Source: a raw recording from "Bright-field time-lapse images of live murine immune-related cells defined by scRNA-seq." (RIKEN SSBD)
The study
The depositors filmed single live mouse cells, then isolated each with an automated cell picker and assigned its type by single-cell RNA sequencing. One set covers three cell lines (T cell, leukemia, hematopoietic progenitor); the other covers primary CD4+ T, CD8+ T and B cells from blood.

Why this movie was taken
It is one of many recordings pairing a cell's appearance over time with its sequenced type. This cell was assigned to the leukemia line; the file name suggests the three lines were imaged as a mixture. Greyscale bright field, one focal plane, 20x objective, no fluorescent marker; brightness is optical contrast and depends on focus. 30 frames, 1 min apart, 0 to 29 min. The field is a 32 x 32 µm crop, enlarged 4x to 400 x 400 pixels (0.08 µm per pixel as shown; original sampling 0.32 µm), with one fixed contrast. The crop appears to be re-centred on the cell in each frame, so travel across the dish cannot be read, and other objects may shift because the crop moves. Any other cell in view is of unknown type. No treatment, stimulus or control is recorded; medium, temperature and substrate are unknown.

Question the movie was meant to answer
No specific question is recorded for this cell. What can be asked is: do its outline, orientation and visible internal texture change over 29 min, and if so, how and when?

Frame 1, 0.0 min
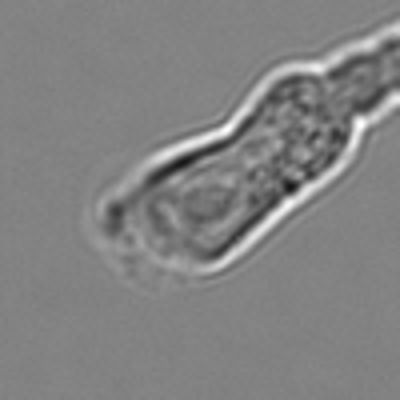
This is a single mouse leukemia-line cell, typed by sequencing after filming. Its shape is set by the actin cortex under the membrane: in migrating leukocytes generally, actin polymerisation pushes a thin front forward, while myosin II contracts the rear and can draw it into a uropod. Organelles usually distribute along the same axis, with the nucleus in the main body and, in polarised dendritic cells, lysosomes toward the uropod (PMC2276041, PMC8184920). With no stimulus recorded, the movie probes how far this cell's shape, orientation and internal layout change spontaneously over 29 min.

The cell is already strongly polarised, not rounded as a resting suspension cell would be. Its body is about 22–24 µm long and 8 µm wide, with straight flanks that suggest a cortex under tension. At one end, a faint, low-contrast fringe spreads beyond the body, probably a thin lamella and so the likely leading edge. Just behind it lies a smooth region with an oval inclusion, probably the nucleus with a large nucleolus, as is common in proliferating cells. Granules and vesicles crowd the opposite half, which fits organelles gathered behind the nucleus.

Past a constriction, a narrower, textured process leaves the field. It may be this cell's own trailing tail or an attached neighbour of unknown type. Whether the cell is migrating cannot be judged from one frame.

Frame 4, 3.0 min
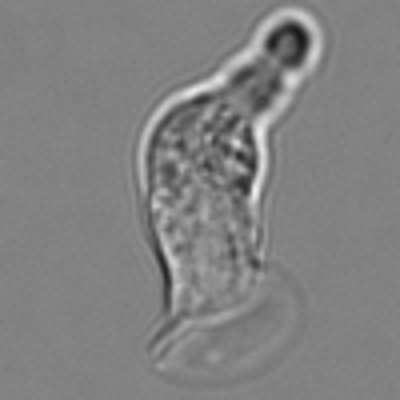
The cell is crawling front-first and steering. The faint background texture stays fixed from frame to frame, so travel can be read against it despite the re-centring: the body moved about 8, 5 and 3 µm in successive minutes, and its heading turned by roughly 90°. By 1 min the granular body has shortened into a ball about 10 µm across, with a clear cone and thin fringe still ahead of it; by 2 min it is elongated again. The front advanced throughout the rounding, so the ball probably formed as myosin II contraction brought the rear forward, although the tip of the rear lay outside the field at 0 min.

The fringe persists and by 3 min has spread into a nearly organelle-free sheet about 13 µm wide, which supports a lamella driven by actin polymerisation. It has swung about 70° to one side and the body bends behind it, as when a leukocyte turns by biasing its existing front.

The rear process now shows a rounded knob and trails along with the body, making it more likely the cell's own uropod than a neighbour, although a small attached body remains possible. Granules still crowd the rear half, so polarity was kept. The oval inclusion is no longer distinct, leaving its identity as nucleus and nucleolus uncertain.

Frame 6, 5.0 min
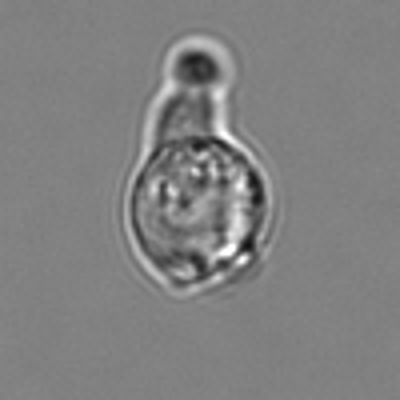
The cell has rounded up a second time, by bringing its rear and body forward to a halted front rather than by pulling the front in. From 3 to 5 min the leading edge stayed within about 1 µm of the same place on the dish, while in the last minute the body advanced about 6 µm and the knob about 8. By 4 min the lamella is narrower and looks folded, and the front of the body is rounder. By 5 min only a small point and a scrap at one flank remain, and a ball about 11 µm wide occupies the ground the sheet had covered. This fits stalled actin-driven protrusion with myosin II tension shortening the cell behind it; bright field cannot show whether the sheet was absorbed or overridden.

The rear behaves differently. Its knob and stalk persist and swing into line with the body, so the uropod is stable in form but is dragged along, not anchored. At 4 min the body tapers into it without a border, strengthening the view that it belongs to this cell; the sharp arc at 5 min is probably the ball's edge, perhaps lifted above the stalk. Granules now lie around much of the ball, so the internal front-to-rear layout has weakened.

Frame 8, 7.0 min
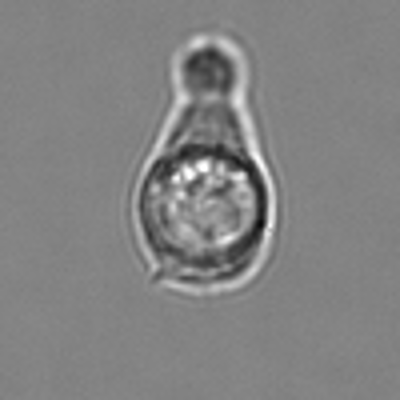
The cell ran another full extension and contraction within two minutes, keeping the same axis. By 6 min it had stretched from about 20 to 26 µm including the knob: a pointed front advanced about 9 µm in place of the broad lamella, while the knob followed by only about 4. By 7 min it had collapsed back to a ball about 10 µm wide, this time from both ends, with the front retreating about 3 µm and the knob coming up about 2. Such quick reversals suggest that actin-driven protrusion forms readily but does not hold, perhaps because adhesion is weak or myosin II contraction soon follows. One-minute sampling may miss faster cycles.

At 6 min a shallow waist separated the granular rear from the smoother front, perhaps a local cortical constriction. After the collapse, a thin crescent and a small spike remained at the front, possibly residual lamella and a retraction fibre.

The stalk now broadens smoothly into the body's flanks, further supporting a uropod of this cell. The arc across its base vanished during extension and returned with rounding, as expected of the ball's edge. Bright granules line the uropod side again, so internal polarity has partly recovered.

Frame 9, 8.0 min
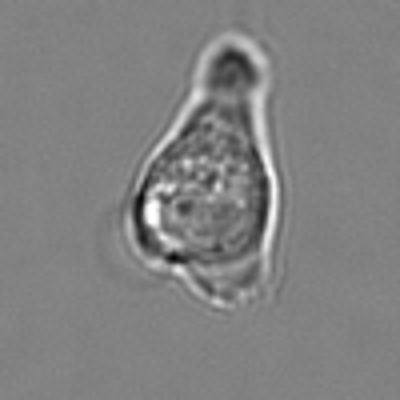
The cell is extending again, with two candidate fronts, and has moved about 4 µm forward with its uropod following about 3. A thin, nearly granule-free sheet about 7 µm wide and 3 µm long has emerged from one side of the leading end, with a ragged tip. Beyond a sharp notch, the other side is a blunt bulge, and a fainter fringe about 2 µm wide lies along its flank. Actin polymerisation has probably restarted in both sectors, so the direction of the next turn is undecided.

The rear body is relaxing out of the ball at the same time. The arc across the uropod's base has disappeared and fine granules now fill the tapering cone almost to the knob, so cytoplasm and organelles probably flow back into it as the body flattens. That continuity again favours a uropod belonging to this cell. Faint lines now trail beyond the knob, opposite to the direction of travel; they are probably retraction fibres, which migrating cells leave in their wake (PMC9786993).

A smooth, rounded region with a dark spot lies between the granules and the new front. It is probably the nucleus with a nucleolus, restoring the layout of the first frame. The bright flank patch may be refraction at the steep bulge.

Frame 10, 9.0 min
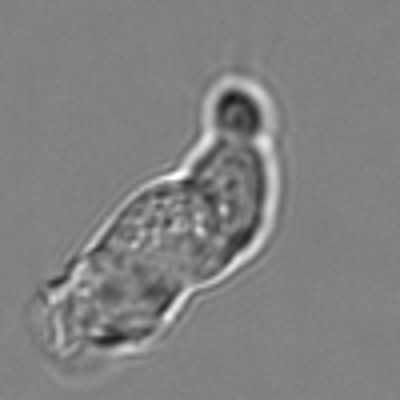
The cell has re-extended and turned, toward the blunt bulge rather than the ragged sheet. Within a minute it lengthened from about 21 to 26 µm including the knob, its front running about 9 µm ahead while the knob moved less than 3, and its front half now bends roughly 45° from the rear. The ragged sheet probably failed or was absorbed while the fringe on the bulge side took over; one-minute sampling hides the handover. The new front is broad, with sharp folds and a faint fringe beyond them, suggesting actin-driven ruffling over a thin lamella.

The uropod keeps its old direction and lags while the body curves behind the new front, consistent with a stiff or partly held rear. Its knob is rounder and its neck more sharply pinched, perhaps by local cortical contraction. Granules now sit mid-cell, with fewer beside the uropod, so cytoplasm has probably moved forward. Dark spots lie ahead of them, but a smooth oval also lies behind, so the nucleus cannot be placed confidently.

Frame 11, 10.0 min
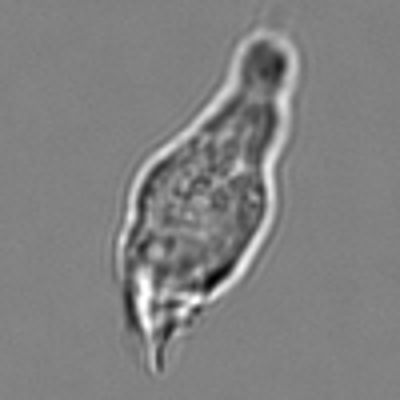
The cell has jumped forward by about 11–12 µm in this minute, with front, body and knob advancing by similar amounts, so it stays elongated at about 27–28 µm. The two views share little background, so the single step is less certain, but the two-minute comparison agrees. Its broad front was replaced rather than pulled in: the ruffled edge and faint fringe seen at 9 min are gone, and the leading end, now well beyond where they lay, tapers through bright, creased folds to a spike about 1 µm wide and 3 µm long. Because the spike's tip is about 12 µm past the old edge, it is probably a new or carried protrusion, not a retraction fibre left at the old front. Actin polymerisation probably drives the advance and myosin II contraction the rear that keeps pace.

The 45° bend has largely straightened, as the rear fell into line behind the front. The body bulges to about 10 µm mid-length.

At the rear, the uropod's neck has widened and runs smoothly into the body, so the pinch at 9 min was transient. Granules now spread from mid-body back into that taper, suggesting some rearward mixing. The nucleus still cannot be placed confidently.

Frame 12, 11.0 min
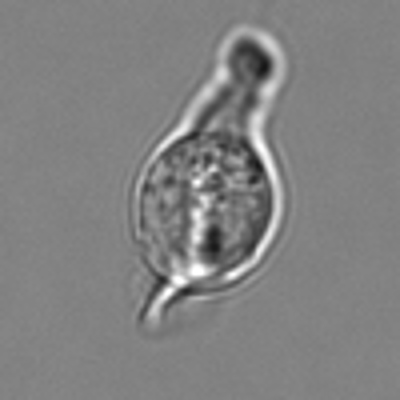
The cell has rounded for the fourth time (after about 1, 5 and 7 min) while still travelling fast. The body advanced about 12 µm and the knob about 13, more than the front's 10, so the cell shortened from about 28 to 24–25 µm as its rear closed up on its front. As at 4 to 5 min, rounding here came from the rear, not from withdrawal of the front. Myosin II contraction probably drives this tail retraction.

The body is now a ball about 11 µm wide, preceded by a curved strand about 4 µm long. The strand's tip lies about 9 µm beyond the spike of 10 min, so it is not a fibre fixed at the old front; a narrow protrusion that is new or carried forward is likelier. A bright, beaded line continues from it into the ball beside a dark streak, perhaps a membrane fold or gathered lamella, though refraction is possible.

The uropod survives being dragged along, but its neck has narrowed and lost its granules, which now crowd the adjoining half of the ball. Cytoplasm was probably drawn out of the taper as the body rounded, and the arc across its base has returned.

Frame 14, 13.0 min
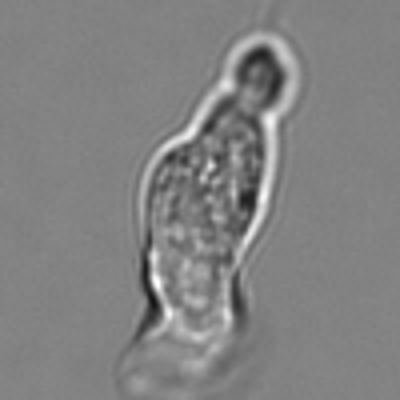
The cell has rebuilt its front after the fourth rounding, in two steps. By 12 min the whole cell had advanced about 5 µm, and the ball had become a wedge with a blunt lobe and faint fringe in place of the strand. By 13 min the front had run on about 6 µm more while the knob moved only about 1. This stretched the cell to at least 29 µm including the knob, close to its length at 2–3 min, and spread its front into a nearly granule-free sheet about 10 µm wide that reaches the field edge. Actin polymerisation probably drives this lamella, pulling out from a rear that has briefly almost stopped.

Behind the sheet the body narrows to about 5–6 µm, perhaps a cortical constriction. The bright line and dark streak in the ball vanished by 12 min, favouring a temporary fold or refraction over a lasting organelle.

Granules have refilled the uropod's taper as the body lengthened, again reversing their loss during rounding. A faint line still runs beyond the knob along the path just travelled, as a retraction fibre would; it may restrain the uropod, but the knob was dragged about 5 µm in the first of these two minutes. The nucleus remains unplaced.

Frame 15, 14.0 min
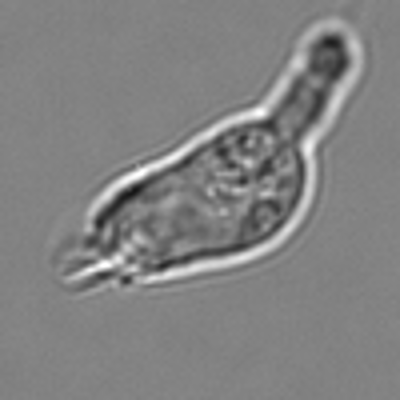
The cell has abandoned its broad lamella and thrown its front to one side around a slow tail. Within a minute the body's centre moved about 7 µm while the knob moved about 2, so the uropod acted as a loose pivot here. The body axis swung roughly 50°, more than the uropod did, leaving a bend at the uropod's base. The leading end is now a creased, pointed tip about 5 µm long, with only a faint fringe beside it. It lies more than 10 µm from where the sheet had been, so a new front has probably taken over as the old sheet lost its grip, though a fast sweep of the folded sheet is possible. The body is still tapered, not rounded.

The uropod's neck has become a distinct stalk about 4 µm wide, now free of obvious granules. Granules have packed into the rear of the body beside it, leaving the front half smooth, so front-to-rear layout is clear again; the nucleus may lie in that smooth half. A dark-rimmed ring about 2–3 µm across at the rear flank could be a large vesicle.

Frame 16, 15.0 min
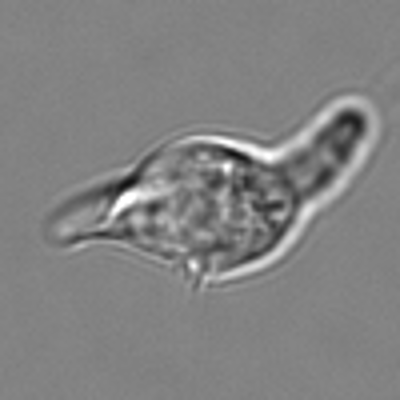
The cell has jumped about 12 µm along its new heading and brought its tail with it. The knob advanced about 12 µm and the front about 9, so the cell shortened from about 29 to 26 µm and its body swelled to about 15 by 11 µm. This fits myosin II contraction pulling in a rear that had lagged a minute earlier. A smooth, blunt lobe about 6 µm long and 3–4 µm wide now leads. Actin polymerisation probably pushed it out, though contraction-driven bleb-like pressure could contribute. The bright streak at its base may be a membrane fold or the body's steep edge.

The creased tip of 14 min was left behind. A small cluster of spikes on one flank sits within about 2–3 µm of that tip's former place on the dish, as expected of retraction fibres or stuck membrane that the cell moved past.

The uropod turned roughly 15° and was carried along with the body, so it is not a fixed pivot. Its knob now merges into an even finger, and a faint line trails beyond it along the path of the tail. Texture has spread through most of the body, and the smooth front half and ring are no longer distinct, so the vesicle reading remains unconfirmed.

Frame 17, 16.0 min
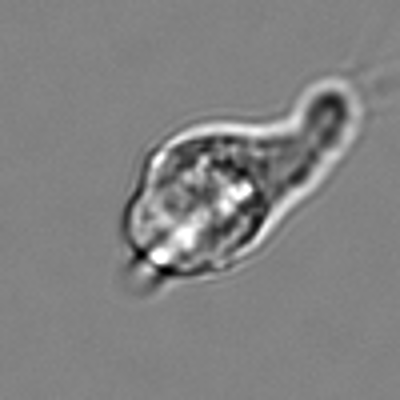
The cell has stopped advancing, withdrawn its new lobe and rounded for the fifth time. Here the front truly retreats: the leading tip fell back several micrometres and the body slid nearly 2 µm rearward, while the knob moved less than 1. The 6 µm projection is gone, leaving an out-of-focus stub about 3 µm wide, pinched at its base, and the body is a near-ball about 11–12 µm across. With the rear holding, myosin II tension probably pulls the unsupported front back instead of drawing the tail forward; the stub could be the lobe's remnant or a small new bleb.

A bright, beaded line runs from the stub into the ball, as at 11 min. Its return with rounding favours a membrane fold or refraction by the thick body over a lasting organelle.

The uropod did not empty into a thin neck this time: its base broadened into a mostly smooth taper, while its end narrowed and the knob re-formed. Several faint lines now fan out beyond the knob, strengthening the case for retraction fibres tethering it to the dish.

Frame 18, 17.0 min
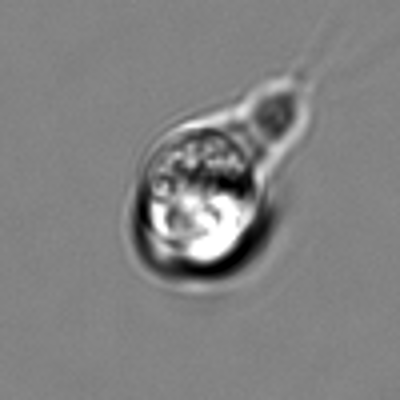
The cell has completed its fifth rounding and probably lost its front hold on the dish. The remaining stub is gone, leaving a smooth, blunt leading end, and the cell has shortened from about 24 to 18 µm including the knob. The front half of the body now refracts strongly within a thick dark rim, while the uropod and rear granules stay fairly sharp. Focus drift alone would not affect one half so selectively, so the front has probably lifted or thickened as myosin II tension gathered the cortex toward the rear.

The uropod has shortened into a stubby cone, its knob now broad and granule-poor, with the arc back across its base. Straight fibres run from the knob's corners, which look drawn out, suggesting the fibres bear tension and tether the cell by its rear. The beaded line of 16 min is no longer distinct, again fitting a temporary fold or refraction. Granules occupy the uropod side, but the front's glare hides whether organelles truly sorted there.

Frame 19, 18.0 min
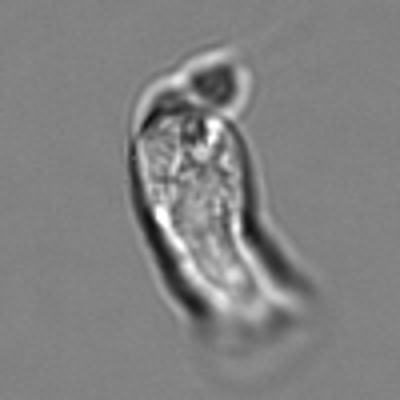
The cell has escaped its fifth rounding by stretching again within a minute, from about 18 µm to at least 24 µm including the knob, and it has done so in a new direction. The ball has become a column about 10 µm wide at the rear, narrowing forward and bending roughly 30° to one side, so its front points about 70° away from the lobe withdrawn at 16 min. The body's centre moved about 6–7 µm while the knob moved about 2, so the cell turned over a nearly still tail. The front flares into a blurred edge with a faint fringe about 10 µm wide, so actin polymerisation has probably restarted a broad protrusion; the blur could mean the sheet is thin or still raised above the focal plane. The front's strong glare has gone as the body lengthened, supporting temporary thickening or lifting at 17 min.

The uropod has not lengthened with the body. It remains a squat, granule-poor cap, with its knob tilted to one side and a fainter line still running from it. The arc across its base persists this time, so my earlier link between that arc and rounding alone was too simple: it probably marks a thick body edge overhanging the uropod. Texture now extends from rear to front, giving no clear organelle polarity.

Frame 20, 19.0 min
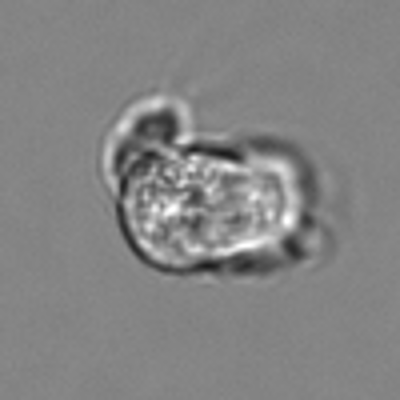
The cell has pulled in its new protrusion and swung sharply, so the stretch at 18 min was again short-lived. The broad front fringe is gone, and the body has shortened from about 18 to 15 µm, leaving a blunt end with a small, out-of-focus lobe at one corner. Myosin II contraction probably shortened the body after the front lost its grip or actin support; the lobe may be a bleb, a remnant or a new protrusion.

The front now points roughly 60° from its previous heading, toward the side to which the body was already bending, so that bend was probably the start of this turn. The uropod's knob and faint fibres kept nearly their old direction and now sit at one rear corner of the body. This fits a tethered hinge, although the knob had turned with the body at 15 min.

Coarse granules fill the uropod half while the front half looks smoother, so organelle polarity has partly returned.

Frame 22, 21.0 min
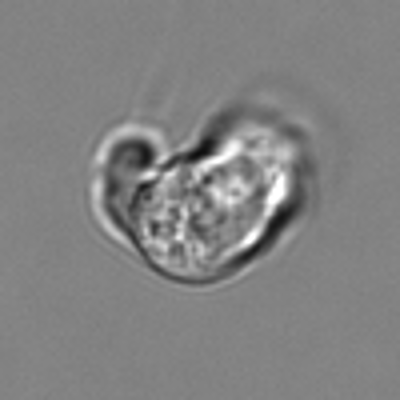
The cell has continued the turn it began around 18 to 19 min and is now doubled back on itself. The body first lengthened again by 20 min, from about 15 to 19 µm, without changing heading, then swung its front roughly 45° toward the uropod side by 21 min. Front and knob now flank a notch in a kidney-shaped cell, and the front points roughly along the faint fibres it had been facing away from. Protrusion biased to that side, with cortical shortening on the notched flank, would give this U-turn; a loosely held body swinging about its tethered rear is also possible.

The small lobe of 19 min had gone by 20 min, so it did not guide the turn. The front's strong glare at 20 min and its blurred hood now suggest it is thick or raised rather than a firmly spread lamella.

Fine granules entered the uropod's base during lengthening, then left a smooth cap as the body shortened, repeating the earlier exchange of cytoplasm. Granules remain rearward; a smoother front region might hold the nucleus.

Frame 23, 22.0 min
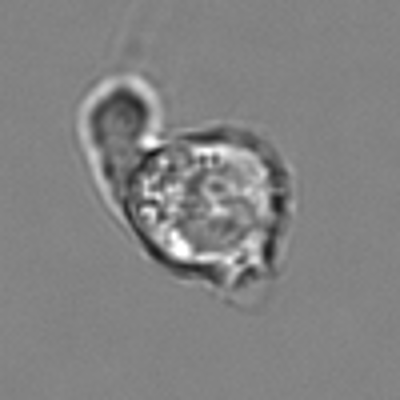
The cell has abandoned its U-turn by starting a new front rather than completing the swing. The raised, blurred hood beside the uropod has gone, and a thin, granule-free fringe about 4 µm wide now projects nearly opposite the uropod, roughly 120° from the old front. Actin polymerisation has probably restarted there as the old side retracted, although one-minute sampling cannot exclude a fast swing back.

The body has rounded to about 11–13 µm, much like the earlier balls, and its outline is sharper. It may have settled closer to the dish, though a focus shift could contribute. The knob moved less than 1 µm in this minute, while the uropod uncurled and lengthened to about 8 µm and stayed granule-poor, so it was probably drawn out from its base by the body moving off, without much organelle inflow. A faint fibre still runs from its knob, consistent with a tether.

Coarse granules crowd the uropod side. Ahead of them, a smoother oval about 6–7 µm across holds dark spots, one ringed; this is the clearest candidate nucleus with nucleoli for some time, restoring the original front-to-rear layout.

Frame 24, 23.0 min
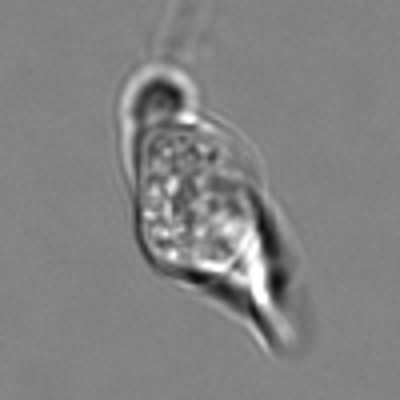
The cell has turned the small front that appeared at 22 min into a full extension, which supports a new protrusion there rather than a brief flicker. Within a minute it lengthened from about 22 to 25 µm including the knob and its body narrowed by about 1 µm. The front moved about 4 µm ahead while the knob shifted only about 1, so the cell is stretching away from a still tail. The leading end is now a tapering cone roughly 7–8 µm long with a faint fringe at its tip. Actin polymerisation probably drives this front, and bright converging ridges along the cone suggest membrane folds or cortex drawn taut toward it, though refraction at a steep edge contributes.

The uropod has shortened to about 5 µm, as granule-filled body now reaches almost to its knob; its base has probably been absorbed into the lengthening body. Two faint, roughly parallel fibres trail from the knob, strengthening the tether reading.

A thin, granule-free veil bulges from the flank beside the knob, either a side lamella or a shallow bleb. Granules now spread more widely, and the oval candidate nucleus is no longer distinct.

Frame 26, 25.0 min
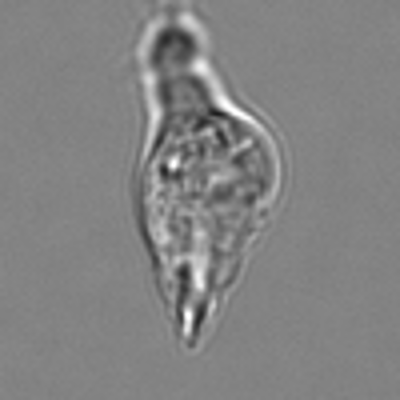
The cell has resumed fast travel, and its front kept advancing while changing shape. The leading edge and the body both moved about 7 µm in each of these two minutes, and the knob, which had barely moved before, was pulled along by about 5 and then 8 µm. The cell therefore stayed about 25–27 µm long. By 24 min the cone had been replaced by a spike about 2–3 µm long with a faint fringe, ahead of an oval body about 14 by 11 µm; the spike lay about 7 µm beyond the old cone tip, so the cone was overtaken, not simply pulled back. A bright curved streak beside the spike recalls those at 11 and 16 min, again suggesting gathered membrane or refraction. By 25 min a pleated cone had formed farther on, turned roughly 35° from the 23 min front and nearly in line with the uropod. Actin polymerisation probably keeps this front moving, while the folds suggest cortex drawn toward a narrow leading end.

The uropod lengthened to about 8 µm and emptied of granules by 24 min, as expected if the body pulled away from a lagging tail, then shortened to about 7 µm without refilling. The flank veil vanished by 24 min, and that flank now bulges. Granules spread into the cone's base, leaving polarity weak and the nucleus unplaced.

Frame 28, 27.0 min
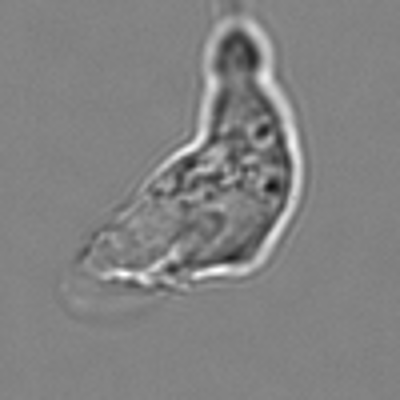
The cell keeps travelling at about 7 µm per minute and steers its front to one side, holding the turn for two frames. By 26 min the pleated cone was gone and the front half had bent roughly 45° into a blunt end with a small lobe and faint fringe. By 27 min it pointed slightly further that way, and the fringe had become a thin, granule-free sheet about 8 µm wide. Actin polymerisation probably spreads this lamella, while the jagged, bright edge behind it suggests folded membrane or ruffles.

The uropod kept nearly its old direction but was not a fixed hinge: its knob was dragged about 6 µm in each minute, keeping pace with the body, and the fibre beyond it lies back along that path. Steady rear retraction, probably by myosin II, therefore accompanied the advancing front. The uropod's long finger at 26 min had opened into a cone by 27 min as granules entered its base, so cytoplasm inflow accompanied this extension. Granules and ringed, probably vesicular bodies now crowd the rear, leaving the front half smooth. That restores organelle polarity; a smooth oval near the front at 26 min may be the nucleus, but its border was not retained.

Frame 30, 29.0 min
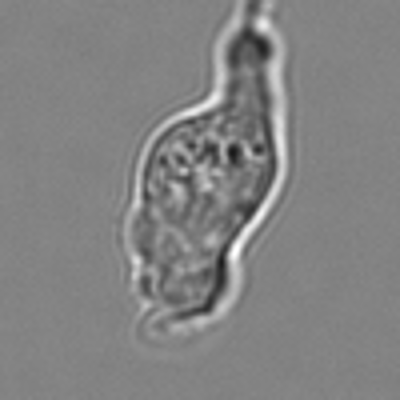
The cell has nearly stopped, holding its turn for one more minute and then dropping it. At 28 min its lamella wrapped around the tip as a thin sheet about 10 µm wide, still pointing roughly 45° from the uropod, but the body advanced only about 3 µm. By 29 min it had moved less than 1 µm further; the sheet had shrunk to a folded, hooked rim with a faint fringe, and the front half had straightened nearly into line with the uropod. Small lobes along the flank it had been turned toward may be gathered lamella, ruffles or blebs. Protrusion there probably failed, letting cortical tension realign the body, though it has not rounded.

The uropod emptied into a smooth finger by 28 min while the front stayed extended, so granules can leave it without rounding. They now band across the rear body. The knob moved less than 1 µm in each minute, and the process beyond it looks thicker and draws its tip out, consistent with a loaded tether that may be helping to stall the cell.

Over 29 min, then, the cell crawled roughly 155 µm of path for about 87 µm of net travel. Its outline and front direction kept changing within a minute or two, whereas the uropod persisted and granules mostly stayed rearward.

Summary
This leukemia-line cell behaved as a polarised, migrating amoeboid cell. A changeable front, probably driven by actin polymerisation, led; a narrow, knobbed rear process, most likely its uropod, persisted and trailed. Read against the fixed background texture, it crawled about 155 µm in 29 min for about 87 µm of net travel, averaging 5 µm per minute and reaching about 12 at 9–11 and 14–15 min. It was elongated at 0 min and rounded at about 1, 5, 7, 11, 16–17 and 22 min, stretching out again within a minute or two each time; from 23 min on it stayed at least 24 µm long. A lamella or fringe was present from 0 to 4 min and again around 8–9, 12–13, 18, 22 and 26–28 min, never for more than a few minutes.

Travel was front-first until 15 min. The cell then stalled, slid back toward its tail, folded into a U by 21 min and restarted nearly opposite the uropod at 22 min, so at 23 min it lay within about 4 µm of its 13 min position. It ran on at about 7 µm per minute until 27 min and nearly stopped by 29 min. Granules mostly stayed toward the uropod, though they mixed forward at times. Molecules and adhesion were not imaged, so the mechanism is inferred.

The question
The movie answers clearly for outline and orientation, and partly for texture. Outline alternated between elongated (0, 6, 9, 13, 29 min) and rounded (5, 7, 11, 17, 22 min). Front direction changed at 1–3, 9, 14, 18–22 and 26–29 min. Granules shifted between rear clustering (0, 14, 27, 29 min) and wider spread (5, 15, 18 min), but focus and cell thickness also alter texture, and the nucleus could not be followed. Changes were irregular; whether the lack of balls after 22 min is a trend cannot be told from seven frames. Travel rests on the background staying fixed, as it does around a motionless cell from the same set. One-minute sampling hides intermediate steps. One cell cannot show what is typical of the line: in three other leukemia-line recordings the cells were mostly round, one motionless and two slower, without a lasting uropod. In cultured human chronic lymphocytic leukemia cells, 10–38% polarise spontaneously (PMC7010256).

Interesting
1. Shortening came in two forms. At 4–5, 10–11 and 14–15 min the rear advanced more than the front, so the cell kept moving; at 15–17 and 18–19 min the front retreated over a nearly still tail, and the cell lost ground or turned. At 6–7 min both ends moved in. Moderately sure of the pattern, unsure of the cause. Whether the rear or the front lets go first may decide between progress and reversal. Film every few seconds with actin and myosin reporters plus interference reflection for adhesion, then inhibit myosin II.

2. Faint fibres beyond the knob (8–29 min, thickest at the end) lie back along the tail's path, as retraction fibres do. The tail was dragged at 3–13 µm per minute for much of the movie but moved about 2 or less at 15–23 and below 1 at 27–29 min. Between 15 and 23 min it crept about 10 µm back toward its 14 min position, as a loaded tether might pull it, although the reversing body could have dragged it. Confident of the fibres, less sure that they bear load. Label the membrane and cut the fibres by laser to look for recoil.

3. Granules entered the process during some extensions (8, 13, 27 min) and left during some contractions (11, 21 min), but not at 25 or 28 min. Cortical pressure may move cytoplasm between compartments. Low to moderate confidence, because focus could mimic it. Track labelled lysosomes and nucleus in three dimensions.

